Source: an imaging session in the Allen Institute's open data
# Inhibitory cells of visual cortex rise together with running and part ways when the screen goes blank

While this mouse watched flashing pictures, the inhibitory neurons of its primary visual cortex looked much like one population. Most answered every flash, and 85% became more active when the animal ran. A single missing flash broke that unity. About a quarter of the cells, mostly near the cortical surface, climbed through the gap, while nearly half sank.

The climb looks like a signal that an expected picture has failed to arrive. This session suggests something plainer. When the pictures stopped for good, the same cells went on climbing and stayed high for minutes. The blank screen before the task had not favoured them over flashes, so they behave like cells that rebound when pictures are taken away. They did so on a day with nominally new pictures, when earlier work would predict little climbing.

## The circuit and the experiment

Other work divides cortical inhibitory neurons into a few families. Parvalbumin (PV) cells inhibit the cell bodies of excitatory neurons, and somatostatin (SST) cells inhibit their dendrites. Cells containing vasoactive intestinal peptide (VIP) are concentrated in the upper layers and mainly inhibit SST cells, which inhibit them in return. Layer 1 has its own inhibitory cells, lying among the inputs from distant brain regions.

In this five-month-old male, the calcium indicator jGCaMP8s was expressed across inhibitory families. They can therefore be watched side by side, but no cell can be assigned to a family. The account covers 405 cells imaged concurrently at eight depths, from 30 to 318 µm, roughly layer 1 to the bottom of layer 3. Activity is given as ΔF/F, the fractional change in a cell's fluorescence. For scale, the median cell rose by 0.05 after an ordinary flash.

For an hour, a natural image flashed for 250 ms every 750 ms, and the mouse earned water by licking when the image changed. There were 229 changes, and 185 flashes were omitted. By protocol this session introduces eight images not used in training. Five minutes of grey screen came before and after the task, and a short film, repeated ten times, ended the session.

The mouse supplied a useful contrast by quitting. It caught 86% of changes in the first 33 minutes, though it also licked too early on two thirds of trials, and 5% in the last 17. While working, it ran most of the time and braked by about 12 cm/s at every flash. After quitting, it alternated sprints with rest, and the braking shrank to under 2 cm/s.

## 1. A missing flash sorts the cells by depth

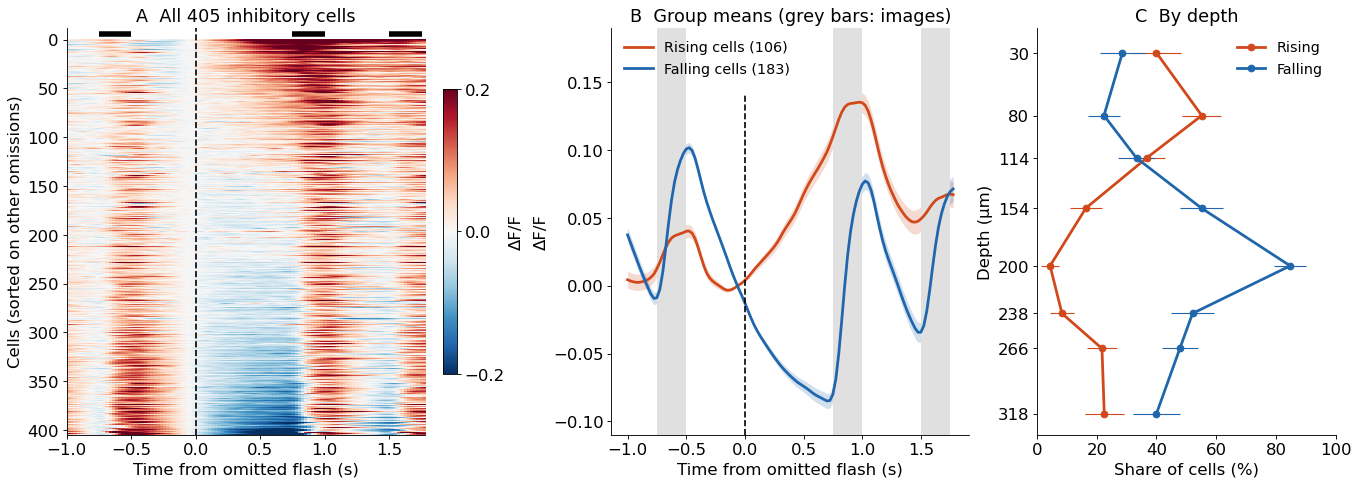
During an omission, 106 cells (26%) rose and 183 (45%) fell, each group by a median of about 0.07 before the next picture arrived. I will call them rising and falling cells, although they are the two ends of a continuum. A cell's place on that continuum was very stable: its average responses to alternate omissions correlated at 0.96 across the population. The rise belonged to the cell bodies, since the surrounding mesh of axons and dendrites rose less than a tenth as much.

The balance shifted steeply with depth. Rising cells made up 40% of the sample at 30 µm, 55% at 80 µm and 37% at 114 µm. At 200 µm they were only 4%, and 85% of the cells there fell. Unexpectedly, rising cells returned deeper down, making up 22% at 266 and 318 µm. Signal leaking from the shallow planes does not explain this, because the share was 21% among deep cells with no cell at the same position in the plane scanned with them.

Falling cells were the more visual group, with a median flash response of 0.077 against 0.025 in rising cells. Their fall is probably just calcium draining away when the next pulse of excitation fails to come. My guess is that they are largely PV and SST cells, and that the shallow rising cells include many VIP cells, which are known to ramp during omissions (Garrett et al., 2020, eLife). The rising cells in layer 1 and in the deepest planes may be other types.

## 2. The rising cells stay high for minutes after the pictures end

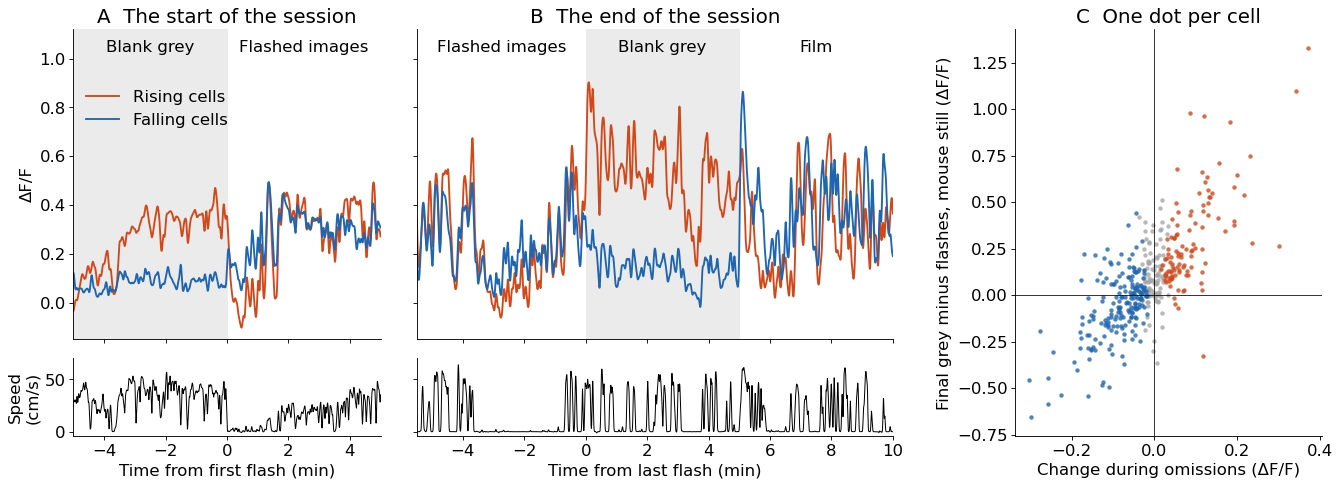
A cell that reports a broken expectation should respond when the flash is due and settle once flashes are no longer expected. After the last flash of the task, the rising cells instead climbed for about three seconds, from 0.4 to 0.9, and stayed elevated for most of the five minutes of grey. The falling cells stayed low. When the film began, the gap between the groups closed.

Running does not account for this. With the mouse still, 97% of rising cells were more active on grey than in the last ten minutes of flashes, against 34% of falling cells. With the mouse running, the figures were 80% and 13%. In either state, a cell's average response to omissions predicted its preference for minutes of grey, with a rank correlation of 0.70.

Blankness alone was not enough, however. On the grey screen before the task, only 45% of rising cells were more active than during the early flashes, and the group showed no net preference. Its brief dip when the flashes began came as the mouse stopped running. Omission responses still predicted a cell's preference (correlation 0.52), but mainly because the falling cells preferred pictures. The rising cells' later preference for grey, seen in a single block, may therefore be largely a rebound from an hour of stimulation.

The climb did not need the task. It averaged 0.12 while the mouse ran and worked, 0.08 while it sat still, and 0.09 after it had quit. In the running mouse it began about 0.2 s before the flash was due, and an arriving flash cut it short. In the resting mouse fluorescence rose only after the due time, though estimated spiking had already begun to creep up. Such timing could reflect either anticipation of the next picture or recovery from the last.

I favour recovery from inhibition. Each picture would excite cells that suppress the rising cells, and the suppression would wear off in the gap, faster when running adds excitation. This agrees with the opposite contrast preferences of VIP and SST cells (Millman et al., 2020, eLife). It also agrees with spike recordings in this task, in which visual cortical neurons ramp straight through the time of the omitted image (Nitzan and Buzsáki, 2025, Science Advances). Pictures do more than suppress these cells, though: a changed image briefly excited half of them, or a quarter if all signal from the surrounding mesh is discounted.

## 3. New pictures did not abolish the climb

Garrett and colleagues found that VIP cells ramp during omissions of familiar images, but are driven by novel images and show little omission activity among them. If the images were as new to this mouse as the protocol implies, one might expect the climb to be absent here, or to grow as they became familiar. It averaged 0.088 in the first ten minutes and 0.082 in the last ten.

Other signs of growing familiarity were modest. With the mouse running, the population's response to a repeated flash slipped from 0.066 in the first five minutes to 0.056 after the first quarter of an hour. The response to a change did not decline at all.

Without a familiar-image day for comparison, I cannot say whether novelty had weakened the climb. It may be a remnant of a larger one. Alternatively, a label that covers all inhibitory families may reveal climbing cells that a VIP label misses.

## 4. Running lifts nearly every cell, by an amount that depends on the screen

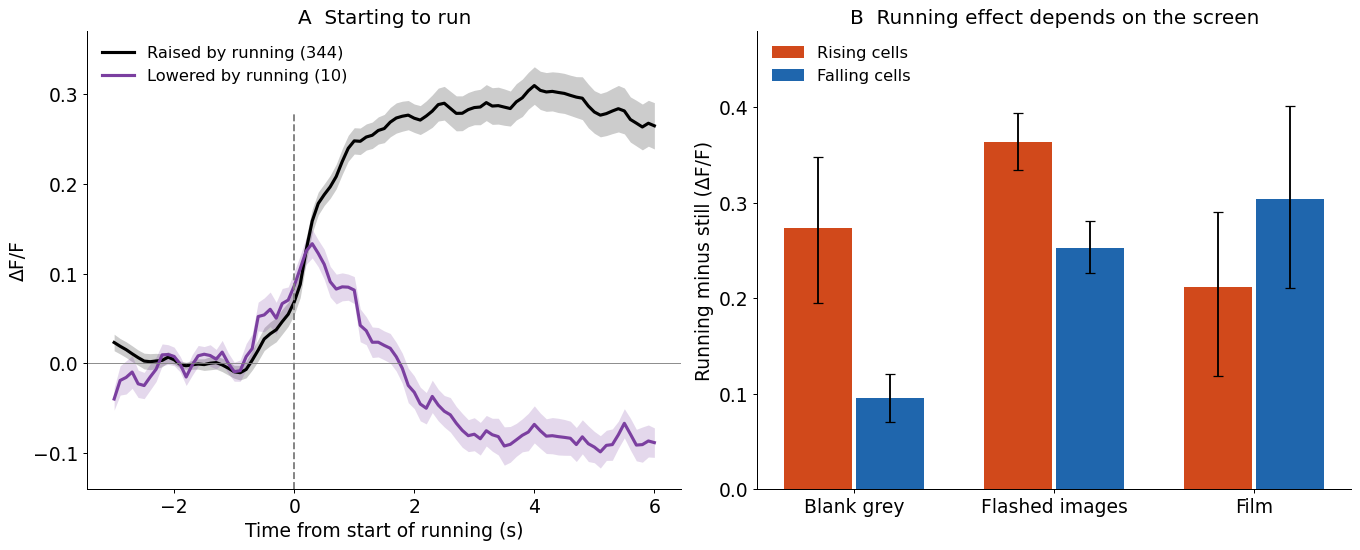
In the last 27 minutes of the task, when sprints and rest alternated, running raised 344 cells (85%) and lowered only 10, about half of those marginally. The median shift was 0.26, about five times the response to a flash, partly because calcium builds up under sustained drive. The rise was half complete 0.3 s after the mouse set off, and most of it was reached at speeds of 10 to 20 cm/s. It was weakest in the deepest plane, at 0.14. The same cells were most affected earlier in the session, while the mouse was working (rank correlation 0.86).

The ten lowered cells were not mirror images of the rest. As a group they first rose by 0.12 when running began, then crossed below their resting level after about two seconds and settled near −0.08. Nine lay at 200 µm or deeper. They may receive the common excitation and then be overtaken by slower inhibition, though up to half of the early rise could come from the surrounding mesh.

The falling cells gained most when there was something to look at. Running raised them by 0.25 during flashes and 0.30 during the film, but by only 0.10 on grey, at nearly identical speeds. Rising cells kept a large effect throughout: 0.36, 0.21 and 0.27. On grey, running lowered 43 cells, including 16 that it had raised during flashes. Movement of the brain under the microscope would not depend on the screen in this way.

Dependence on context is known, especially for SST cells, which respond to running during visual stimulation but barely do so in darkness, where most PV and VIP cells still respond (Pakan et al., 2016, eLife). One reading is that rising cells receive a fairly direct arousal input, perhaps acetylcholine, whose receptors differ systematically among inhibitory types (Bugeon et al., 2022, Nature). Falling cells would inherit much of their boost from visually driven excitatory neighbours. Running and arousal cannot be separated here.

## 5. A change doubles the response, whether or not the mouse reports it

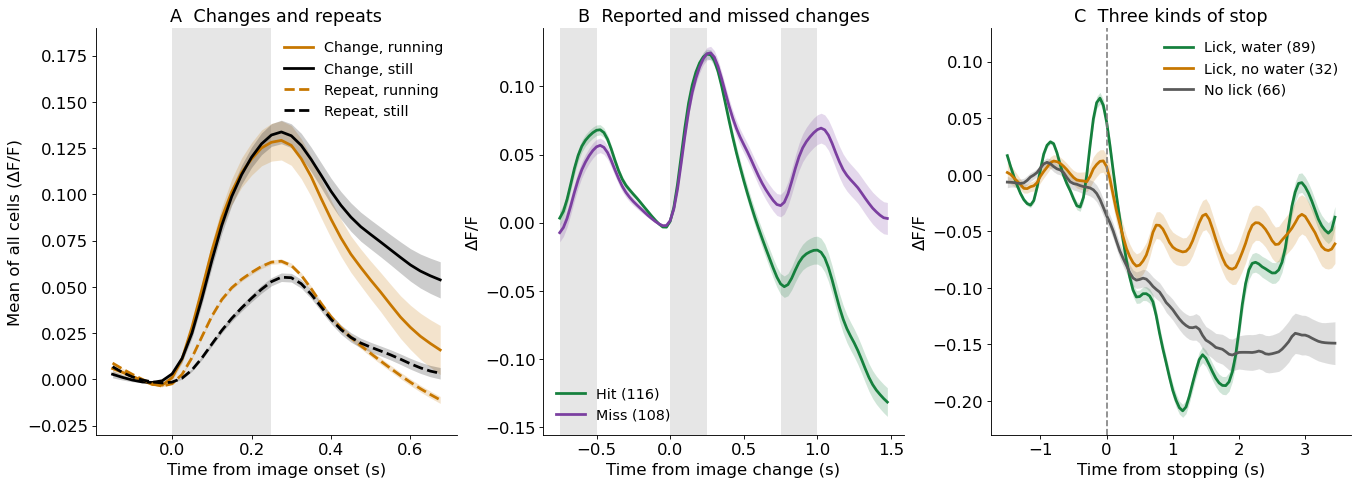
A changed image raised the average cell by 0.107, against 0.054 for the flash before it. The response grew in 279 cells (69%) and shrank in 11. The ratio was 2.2 to 2.4 in the upper four planes and about 1.8 in the lower four. On changes that drew no lick, the extra response was gone by the very next flash.

A slower memory lay beneath this fast one. Changes that followed 10 to 15 flashes of the old image evoked 0.099, and those that followed more than 25 evoked 0.122. The trend held after allowing for image, running and time in the session. The history of the incoming image mattered too: it evoked 0.094 if last seen within 30 s, and 0.124 after more than two minutes away. Whether the previous change had been rewarded made no detectable difference. Synapses that weaken with use and recover slowly could produce these effects, and such depression has been proposed as the memory behind this task (Hu et al., 2021, PLoS Computational Biology).

The response was 0.108 on hits and 0.106 on misses. The two averages parted only after about 0.5 s, when the mouse had already braked on hits and was about to lick (median 0.58 s). Across the whole hour the pattern over cells did distinguish hits from misses, but most misses came after the mouse had quit. The distinction was borderline while it was giving up, and no better than chance within the working period, though with only 16 misses to test. This circuit evidently went on registering changes after the mouse had stopped reporting them.

Running made changes stand out less. It enlarged the response to repeats by 27%, or by more if rest is defined strictly. It left the response to changes the same, within an uncertainty of about 17% from only 20 changes during running. A ceiling on the indicator could contribute, and estimates of spiking suggest that both responses grew, roughly twofold for repeats and 1.5-fold for changes. Both measures have running favour the repeated image, as if it partly relieved adaptation.

## 6. Stopping to drink lowers the whole population

When the running mouse stopped for water, 374 cells (92%) dropped and only five rose, all five in the two deepest planes. The mean drop was 0.18, larger than the change response that preceded it, and it was over in about three seconds as the mouse set off again.

Part of this is probably the loss of running drive. Spontaneous stops produced a drop of 0.13 with a similar pattern across cells (correlation 0.73), though they came mostly late in the session and from a higher level of activity. On the 21 hits made from a standstill, activity rose by 0.10, partly in response to the change itself, so drinking does not always bring a net fall.

Wheel speed is not the whole explanation, however. When the mouse stopped just as completely to lick and got nothing, activity fell by only 0.06. My guess is that the cells follow an internal state of readiness, which persists through a fruitless lick and relaxes during drinking. Rewarded stops also involved about three times as many licks and always followed a new image, so the cause remains open.

## 7. Broadly responsive cells still identify the picture, and almost none is idle

Most cells were unselective in the sense of answering many images. In all, 311 (77%) rose more after a repeated flash than at the same moment in an omission, and 198 rose after each of the eight images. Discounting all signal from the surrounding mesh, which also answers flashes, leaves about 260 and 120. Yet the cells' graded levels of activity were so dependable that the population identified the image on 99% of held-out repeats, where chance is 12.5%. The 35 cells at 30 µm, in layer 1, alone reached 80%, at least as good as an equal number from any other depth. Inhibitory cells probably gain this broad but biased tuning by pooling many differently tuned excitatory inputs.

The calcium pattern outlasted the picture. At the end of an omission, more than a second after the last image, it still identified that image 83% of the time. Five flashes after a change, the previous image could be picked from the seven alternatives 45% of the time. This is probably lingering calcium rather than a memory held in spiking: estimated spikes identified the image 86% of the time during a flash, but only 17% at the end of an omission.

Only 25 cells (6%) showed no clear, prompt rise or dip to any repeated image, and 19 of them lay at 80 or 114 µm. They were no noisier than the rest. Twenty were rising cells, and 24 were modulated by running. Even these cells did not ignore the pictures, for in 20 of them the steady level of activity depended on which image was being shown. Completely silent cells might have escaped detection, but among the visible ones, a cell without a flash response usually climbed when the flash was missing.

## What this suggests about the circuit

In this one mouse, two influences organised inhibition in upper visual cortex. Behavioural state moved nearly all the cells in the same direction, while the presence of a picture decided which cells were most active. Pictures favoured those concentrated around 200 µm, and their removal favoured those near the surface.

If the shallow cells are mainly VIP cells, their climb would reduce inhibition of excitatory dendrites when visual input drops away, and so raise sensitivity to whatever comes next. That remains a guess, because neither cell identities nor excitatory cells were observed. The rebound account makes a testable prediction: the same cells should climb after any strong picture is removed, even when pictures come at irregular times and none is expected. Ramps of that kind have been seen in higher visual and parietal cortex of passive mice (Huang et al., 2026, Science Advances).

